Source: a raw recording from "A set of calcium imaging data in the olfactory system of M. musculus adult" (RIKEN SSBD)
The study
A collection of in vivo two-photon GCaMP recordings from the adult mouse olfactory system (sensory neuron cell bodies, their axon terminals in glomeruli, mitral/tufted cells), made to compare activity during nasal airflow and during odors at several dilutions.

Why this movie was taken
It is one odor trial of many, not chosen for what it shows. A living, tracheotomized mouse receives octylamine 1:100 (inferred from the file label) for 12 s, with artificial sniffing, one cycle per 0.6 s (inferred). Mitral/tufted cells, probably their dendrites in glomeruli (inferred), carry the calcium sensor GCaMP3. Both panels show the same 509 x 24 µm strip, 0.66 µm per pixel. Top: fluorescence, gray. Bottom: dF/F against the mean of 48-53 s: black no change, red +30%, yellow +80%, white +150% or more, blue -25%, cyan -50%. Frames are 0.106 s apart, each the mean of 3 scans, from 48.0 to 75.9 s of an 81 s recording. Odor onset is not recorded; about 55 s is inferred. Blur, no offset subtraction and no motion or bleaching correction limit the dF/F; there is one narrow strip and no breathing trace.

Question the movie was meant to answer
Does calcium signal in this strip change around the odor exposure, and if so where, when and in which direction?

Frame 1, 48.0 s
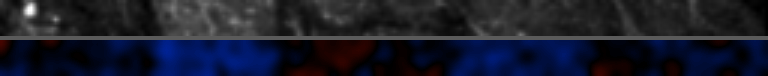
Mitral and tufted cells, the output neurons of the olfactory bulb, are being recorded here through GCaMP3, which brightens when calcium enters as they depolarize and fire. The strip probably crosses the glomerular layer, where each cell's apical dendrite branches into a tuft. From other work, sensory axons expressing one odorant receptor converge on a glomerulus and excite its tufts with glutamate, while periglomerular and short-axon cells inhibit them. Airflow alone can also drive this circuit, partly because some sensory neurons respond to mechanical pressure, so activity can follow each sniff. Octylamine, an amine, should therefore excite some glomeruli and perhaps suppress others through lateral inhibition.

Odor has presumably not yet arrived, but the circuit is not at a uniform rest. Two domains, each roughly 85 µm wide and so about the size of a glomerulus, sit modestly below their own 48-53 s average; one coincides with the brighter, finely textured neuropil. The tissue between them is near its average or slightly above. Since this average includes the present moment, the dip means that calcium in these two domains is higher at other times before odor, probably through airflow-driven or spontaneous activity. It does not by itself show inhibition, and slight tissue movement could contribute.

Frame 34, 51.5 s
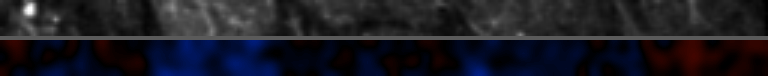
Mitral/tufted tufts in two glomeruli are already being driven rhythmically, once per artificial sniff, before the inferred odor. Calcium in the bright, textured domain swings from about 10% below its 48-53 s mean to 10% above and back every 0.6 s, six times in this interval, without missing a cycle. The second low domain swings about half as far and peaks within about 0.03 s of the first, so the two share a clock. The neuropil around the soma-like spot follows weakly, by about 5%, while the tissue between the two rhythmic domains hardly follows at all. That selectivity, with sharp borders and the soma-like spot steady, rules out movement as the main cause. In other mice, clean air alone locks sensory axons and mitral/tufted cells to the sniff, at least partly through mechanosensation (PMC7378796). These two glomeruli therefore probably receive airflow-driven input, or input from odor traces in clean air. The dip at 48.0 s was simply one low phase of this rhythm.

The end farthest from the soma-like spot behaves differently: about 90 µm of it drifts from roughly 5% below average at 49.6 s to 4% above by 50.3 s and stays slightly raised, with little sniff rhythm. This is a slow, small change in its input or in focus.

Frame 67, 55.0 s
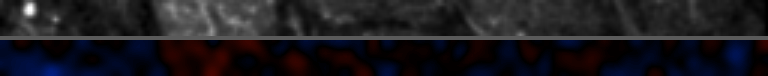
The circuit keeps its pre-odor routine: the textured glomerulus and its fainter partner still receive one pulse of drive per artificial sniff, and no territory has yet begun a response. Tufts of the textured domain continue to swing about 10% either side of their mean every 0.6 s, with peaks at 53.6, 54.3 and 54.9 s no larger than those before. Their slightly raised calcium at 54.4 and 55.0 s is therefore the falling side of ordinary sniff peaks, not increased synaptic drive or an early effect of octylamine. This steady train, always present in the same two glomeruli, shows that their mitral/tufted cells carry ongoing activity that an odor could either raise or remove.

Slower changes ride beneath the rhythm. The far end loses its small rise by 52.7 s and falls lowest, about 8% below average, at 54.4 s before recovering. The second rhythmic domain also sags to about 7% below its mean over a whole cycle near 54.4 s, and then largely recovers. The textured domain keeps its level meanwhile, which argues against uniform dimming; spontaneous changes in input or slight focus change could explain these small dips.

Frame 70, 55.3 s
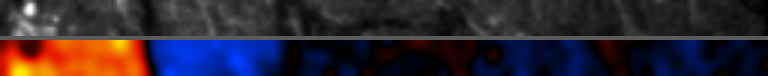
Octylamine has probably reached the circuit: one glomerulus-sized domain is being strongly excited while its neighbour loses its usual sniff-driven drive. Around the soma-like spot, about 95 µm of neuropil is flat at 55.1 s, rises by roughly 20% at 55.2 s and by 40-60% at 55.3 s, right up to a sharp border. Such a shared, bounded rise fits tufts receiving glutamate from one set of sensory axons. Small processes beside the spot brighten, but the spot itself barely changes; it may be an unresponsive cell or a saturated signal.

The bright, textured domain is falling over the same moments. Its dip at 55.1 s, before the neighbour's rise, is the ordinary descent from its last sniff peak at 54.9 s. By 55.2-55.3 s it has passed its usual low of about -10% and reached roughly -20%, at a phase when it would normally be turning upward. Its tufts have thus missed the sniff pulse that excites their neighbour. Reduced sensory input or inhibition by periglomerular or short-axon cells could do this; in other mice, suppressed mitral/tufted calcium nearly always came with reduced glutamate release (PMC8059884). Processes stay in place and the rest of the strip changes little, so movement is unlikely.

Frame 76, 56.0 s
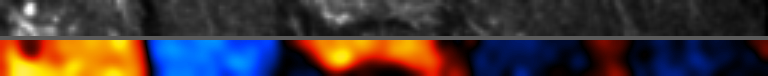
Octylamine now recruits a second glomerulus, in two steps carried by successive artificial sniffs. About 95 µm of neuropil beyond the suppressed domain begins to rise at 55.4-55.5 s, holds near 20% until 55.9 s, then jumps to about 55%, 75% in its brightest tufts, at 56.0 s. Its tufts brighten together and the rise stops at the dark, weakly responsive arc beneath them, as expected for one glomerulus with shared sensory input. It started about 0.3 s after the first glomerulus, and responds strongly only one sniff later, perhaps because its sensory neurons need a second inhalation of odor to be recruited fully.

The first glomerulus peaks near 70% at 55.4-55.5 s, sags to about 50% by 55.7-55.9 s and climbs again at 56.0 s. This follows the same 0.6 s clock that drove its neighbours before odor, so its excitation is also being renewed sniff by sniff.

The suppressed domain instead skips the peak it should have reached near 55.5 s and sinks smoothly to about -30%, then flattens. That course resembles calcium draining away once its sniff pulses stop. It therefore lost its sustained drive, or inhibition now blocks it. The far tissue stays slightly below average.

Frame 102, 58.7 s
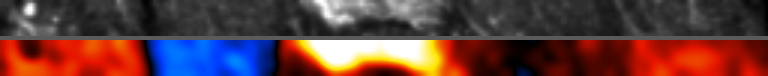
The octylamine response now separates into strong excitation, weaker excitation and a suppression that silences the sniff rhythm. The second glomerulus passes 150% in much of its area by 56.4 s. The dF/F scale saturates there, but its fluorescence peaks near 57 s and is already edging down by 58.7 s. GCaMP3 would probably fade within a second or so, so repeated sniffs must keep driving it. The first glomerulus pulses by about 20% with each sniff while its level, averaged over whole sniffs, falls from about 60% to 40%, perhaps through receptor adaptation, reduced glutamate release or growing inhibition.

The suppressed domain holds near -30%, and its sniff pulses, about 19% from low to high before odor, shrink to about 1% and only begin to reappear near 58 s. Its tufts have been nearly cut off from sniff-timed drive, by lost sensory input or by inhibition strong enough to cancel each pulse.

The far end, about 90 µm, climbs from slightly below average through baseline near 57.3 s to about 20%, reaching 28% at the sniff peak at 58.7 s. It now pulses too, but about half a cycle out of step with the first glomerulus. Such pulsing supports slow recruitment of a third glomerulus over a focus shift, though focus could still contribute.

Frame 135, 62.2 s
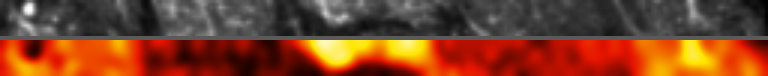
The suppressed glomerulus escapes its suppression while octylamine is, by the inferred timing, still flowing. Its level, averaged over sniffs, climbs from about -27% through -18% at 59.9 s, then more steeply to baseline by 61.0 s, and ends near 8% above it. Its sniff pulses return with it, to about 12% from low to high, so the tufts are again receiving drive timed by each inhalation. Inhibition may be weakening, or sensory input returning.

The first glomerulus pulses by about 25-30% at each sniff. One large pulse at 60.8 s briefly lifts it during its neighbour's recovery, but its average over whole sniffs ends at about 45%, only slightly above the 40% before. That is too small and passing to show an input change shared by the two.

The second glomerulus keeps declining from its peak near 57 s, to about 80%, and 115% in its brightest tufts, by 62.2 s, as expected if its sensory input adapts. As it leaves saturation, its own sniff pulses become visible, peaking about 0.2 s later in the cycle than the first glomerulus. Fading output from it could relieve its neighbour.

The far end keeps rising, to about 60% overall and 80-90% along one dendrite-like process, still pulsing out of step; the tissue before it reaches about 20%.

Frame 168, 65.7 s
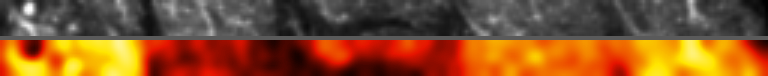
Octylamine's activity pattern is being redistributed among glomeruli while, by the inferred timing, odor still flows, and every territory now beats with the artificial sniff. The second glomerulus keeps losing calcium: averaged over whole sniffs it falls from about 75-80% to 45%, pulsing by 20%, and its tufts dim. Because its neighbours rise meanwhile, falling odor or bleaching cannot explain this; its own sensory input probably adapts, or inhibition onto it grows.

The first glomerulus climbs from about 45% to 70% averaged over sniffs, with pulses of about 30%; at 65.7 s it is near a peak of 80%. Lasting receptor adaptation therefore cannot be the whole story; waning inhibition, perhaps from the fading second glomerulus, or growing sensory drive fits better. The once-suppressed domain settles about 10% above its pre-odor mean, with sniff pulses of about 18%, close to their original size. Its drive is thus essentially restored rather than turned into strong excitation.

About 90 µm of tissue before the far end, the fainter of the two domains that beat before odor, rises from about 20% to 40%, peaking at 54% at 65.7 s, and its pulses double in size. Each sniff therefore drives this late-recruited glomerulus harder. The far end climbs to about 80%, its processes in place.

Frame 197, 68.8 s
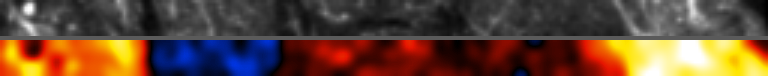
Octylamine has probably just ended: 12 s after the first clear response, the whole pattern reorganizes within about a second. The late-recruited territory keeps pulsing up to nearly 60% until 66.9 s, then misses its next beat and collapses to about 5% by 68 s. So fast a fall suggests that its tufts depended on odor-laden sniffs. One oblique process there stays bright about a second longer than the neuropil, so it stands out briefly; its own cell probably kept firing.

The second glomerulus reaches 63% at 67.2 s, one more ordinary sniff peak, then drops below 10% by 68.2 s. The first keeps about 60%, but its sniff pulses shrink from about 33% to 12%: its excitation is changing from pulsed to nearly steady, as if no longer tied to each inhalation.

The once-suppressed domain weakens slightly from 66.4 s, then falls steeply with the others to about -17% by 68.2 s, its pulses shrinking to about 5%. Suppression this time is shallower than the first. The far end does the reverse, climbing from about 83% to 118% by 68 s and past 150% in places while its pulses fade. Its rise as odor-driven pulses elsewhere collapse suggests an offset response; juxtaglomerular cells with true offset responses are known from other work (PMC3578271).

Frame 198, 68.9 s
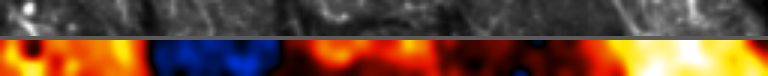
The second glomerulus fires up again, abruptly and largely alone. Within about 0.1 s its calcium goes from roughly 10-30% to about 25-60% above the pre-odor mean. The rise spans most of its width, spares the dark arc beneath the tufts and stops at the border with the late-recruited territory, which stays near baseline. Its processes hold position, so movement is unlikely.

A step this fast and this confined suggests a synchronous volley reaching all its tufts. It comes on this glomerulus's own beat: its peaks have followed the 0.6 s sniff cycle, and only a small bump marked the previous beat near 68.5 s. An inhalation is therefore the likely trigger, carrying residual octylamine or pressing on its sensory axons' mechanosensitive endings, in a glomerulus recovering from adaptation or freed from inhibition. A burst of external tufted cells (known from other work to fire together within a glomerulus) could amplify it.

The first glomerulus and far end remain strongly raised, and the once-suppressed domain stays about 10-20% below its pre-odor mean, so this volley does not visibly spread to them.

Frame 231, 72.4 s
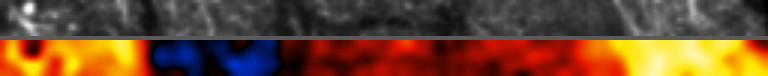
The second glomerulus completes a burst lasting about three seconds, built from one pulse per artificial sniff. Calcium peaks at 69.0, 69.6, 70.2, 70.8 and 71.4 s, growing to about 90% (130% in the brightest tufts) on the second pulse and shrinking on each later one, to about 20% by 72.4 s as the tufts dim in place. The volley was thus the first of a train renewed by successive inhalations, most simply sensory axons still driven by residual octylamine or by airflow. Self-sustaining recurrent excitation is less likely: it would not need each sniff, and slice work found little of it among tufted cells of a glomerulus (PMC8664379).

The late-recruited territory recovers from about 6% to 17%, with its sniff pulses back to about 7%. This weakens my claim that its collapse simply reflected lost odor drive; transient inhibition may have contributed. Its recovery is already visible at 70 s, while the second glomerulus is still near its peak, so relief from that neighbour alone is a poor explanation.

The first glomerulus stays near 65-70% with almost no sniff pulses, and the far end eases from about 120% to 100%, also nearly steady. Their lingering excitation is therefore not paced by inhalation. The suppressed domain relaxes to about -10%, with weak pulses of about 4%.

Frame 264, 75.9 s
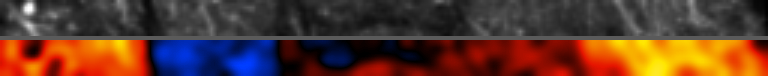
The bulb is winding down unevenly, and most territories have not settled at their pre-odor level. The second glomerulus ends its burst first: its sniff pulses die out and calcium in its tufts falls from about 20% to 5-10% by 73.6 s and baseline by 74.7 s, with patches slightly below. Tissue beyond the dark arc stays raised by about 20%, so it may belong to another compartment, though a small focus shift could contribute.

The suppressed domain does not keep relaxing; suppression deepens from about -10% to -15%, with patches near -25%, while its second neighbour falls silent. Output from that neighbour is therefore not needed to maintain it. Its sniff pulses remain only about a quarter of their pre-odor size, so its sniff-timed drive is still reduced or inhibited.

The late-recruited territory holds near 16% and keeps beating with each sniff, by about 9%, which shows that inhalation still reaches the bulb. The far end declines steadily from about 100% to 65-70%, and the first glomerulus from 65% to about 47%, both nearly without pulses: they are losing a lingering, unpaced excitation. Late dimming is widespread, so bleaching or slow drift may contribute, but the steadiness of the late-recruited territory suggests mostly local decay. Excitation and suppression both outlast the inferred odor by about eight seconds.

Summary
Mitral and tufted cells collect glutamate from sensory axons in glomerular tufts, while local interneurons restrain them; GCaMP3 reports the resulting calcium. Before 55 s, the textured glomerulus and a fainter one before the far end already beat in step, once per 0.6 s artificial sniff, probably driven by airflow. At 55.2-55.3 s, the first glomerulus, around the soma-like spot, rises by 40-60% while its textured neighbour misses its sniff pulse, sinks to about -30% by 56 s and almost stops beating. A second glomerulus starts at 55.4-55.5 s, jumps one sniff later and passes 150% by 56.4 s. The pattern then redistributes: the far end climbs from about 57 s, out of step with the first glomerulus; suppression lifts and sniff pulses return by 61 s; the second glomerulus fades and the fainter one grows until 66.9 s. At 67.2-67.4 s, the inferred odor end, the fainter one collapses, suppression returns and the far end rises past 150% in places. The second glomerulus restarts at 68.9 s for about three seconds, one pulse per sniff. At 75.9 s it is near baseline; the first glomerulus and far end remain raised, no longer paced by sniffs, and the textured domain suppressed. Changing sensory input and inhibition probably combine to produce this sequence.

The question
Largely answered. Calcium changes near the inferred odor onset, in both directions and by territory. The 55.3 s frame shows the first glomerulus excited beside its suppressed neighbour; 56.0 s adds the second. By 62.2 s suppression has lifted and the far end is rising; 68.8 s shows renewed suppression and strong far-end excitation; 75.9 s shows that both outlast the inferred odor. The early changes far exceed the pre-odor sniff rhythm of about 10% either side of the mean. Three further octylamine trials of this strip repeat the sequence; in the one that starts about 0.4 s later, the later events shift with it. In all four the pattern reorganizes 12.0-12.3 s after the first response, matching the 12 s exposure. This ties the changes to odor delivery. Without a blank or another odor, octylamine itself cannot be separated from a valve or flow change, and without a breathing trace the sniff clock is inferred. Slow drift of about 1.5 µm could affect the late far-end values.

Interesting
1. The textured domain loses both its calcium and its sniff pulses, regains both during the inferred odor, then loses most of both again after it. Lost sensory drive or inhibition blocking each pulse could explain this; other work found reduced glutamate release in most such suppression (PMC8059884). I am confident of the sequence, not the mechanism. Image glutamate release and mitral/tufted tufts together, then block GABA receptors locally.

2. The second glomerulus restarts 13.7 s after the first response in all four trials, about 1.5 s after the inferred odor end, and pulses with each sniff. Residual odor reaching recovering sensory neurons, or airflow, could drive it. I am confident that it recurs, but not that it is timed by offset rather than onset. Vary odor duration, and pause sniffing at offset.

3. Excitation in the first glomerulus and far end switches from sniff-paced to nearly steady at odor end, and lasts more than eight seconds. Persistent input from sensory neurons or activity held within the bulb could sustain it; confidence in the switch is high, in the cause low. Image sensory axon terminals alongside, pause sniffing after odor, and add blank and airflow-only trials.

